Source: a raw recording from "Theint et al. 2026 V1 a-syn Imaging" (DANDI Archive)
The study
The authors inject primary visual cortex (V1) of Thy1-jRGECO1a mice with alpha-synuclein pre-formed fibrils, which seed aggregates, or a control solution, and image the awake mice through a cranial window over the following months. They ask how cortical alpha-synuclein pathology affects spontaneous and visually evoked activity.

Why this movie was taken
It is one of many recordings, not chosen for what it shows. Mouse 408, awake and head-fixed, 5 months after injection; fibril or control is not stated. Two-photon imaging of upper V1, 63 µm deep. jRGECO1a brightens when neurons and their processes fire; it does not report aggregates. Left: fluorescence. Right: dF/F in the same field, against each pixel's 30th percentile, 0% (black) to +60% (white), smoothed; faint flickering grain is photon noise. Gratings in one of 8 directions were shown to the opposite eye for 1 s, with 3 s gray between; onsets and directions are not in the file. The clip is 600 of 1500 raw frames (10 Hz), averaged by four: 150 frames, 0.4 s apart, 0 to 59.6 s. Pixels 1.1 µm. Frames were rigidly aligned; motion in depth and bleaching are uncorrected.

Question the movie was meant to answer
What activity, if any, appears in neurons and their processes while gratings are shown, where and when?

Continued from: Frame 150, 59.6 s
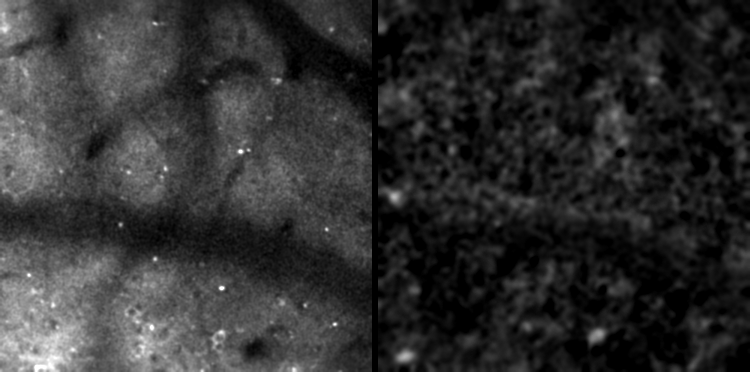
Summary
The dendrites and axons of this shallow cortical neuropil, with dark-centred ringed structures that are probably cell bodies, brighten jRGECO1a when spikes or strong input admit calcium, then dim as calcium is cleared. Here the neuropil was mostly near rest, quietest at 10.4, 30.4 and 37.2-38.0 s. Weak, broad rises came and went, and stronger ones peaked at 13.6, 45.2 and 56.8-57.2 s. They lost roughly half or more within 0.4 s, which Thy1-jRGECO1a can follow, since its signal halved in 110-180 ms [PMC6181368]; speed is therefore no evidence of movement. Lasting changes in fine structure show that movement or vessel change did accompany the last two. Single structures burst separately: a left-edge structure at 2.4 and 47.6 s; two touching rings in turn from 22.4 to 36.4 s; and a small lower-left site at 26.4, 44.8, 51.6 and 54.4-56.4 s. A local group, including a left-edge site, a branching process and a wedge-shaped structure, lit in the same order at 28.0-28.4 and 31.6-32.0 s.

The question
The movie answers it partly. Sparse, brief activity of single cells and processes is well supported, mostly below the large vessel and at the left edge, because the same outlines recur and fade at the indicator's rate while surrounding structure stays still. Field-wide activity is likely at 13.6 s and mixed with movement or vessel change at 45.2 and 57 s. Across fifteen grating periods, the neuropil above the large vessel shows a weak 4 s rhythm, about 1% either side of its mean, in both halves of the minute (p about 0.002, and still 0.004 with the largest rises clipped); it is absent below the vessel on the left. Another recording of this mouse from the same month and depth shows a clearer 4 s rhythm. A modest visual response is therefore likely, though a small grating-evoked movement could contribute. Without onsets and directions, tuning and single responses cannot be tested, and nothing here separates fibril from control.

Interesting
First, the two touching rings fired alternately (upper at 24.0, 31.2 and 34.8 s, lower at 13.6, 24.8, 33.6 and 36.4 s), each around its own rim. They are probably neighbouring superficial neurons with indicator-free nuclei, although pyramidal cell bodies should be scarce this shallow. Confidence is high that this is calcium and moderate for cell identity. A z-stack and later histology would test it.

Second, after the shared rise at 56.8 s, shadowed vessel strips darkened by about 10% at 57.6-58.0 s and refilled by 59.6 s. This could be vessels dilating after arousal or running, which in awake mice raises pyramidal calcium and dilates arteries [PMC7556878], or the brain may have shifted; confidence is low to moderate. Labelled plasma, pupil and running records would separate these.

Third, the repeated sequence at 28.0-28.4 and 31.6-32.0 s, 3.6 s apart, could be a small connected group, axons and a cell sharing input, or a response to successive gratings. Confidence is high that it repeated and low for its cause. Stimulus onsets, faster imaging and sparse labelling would decide.

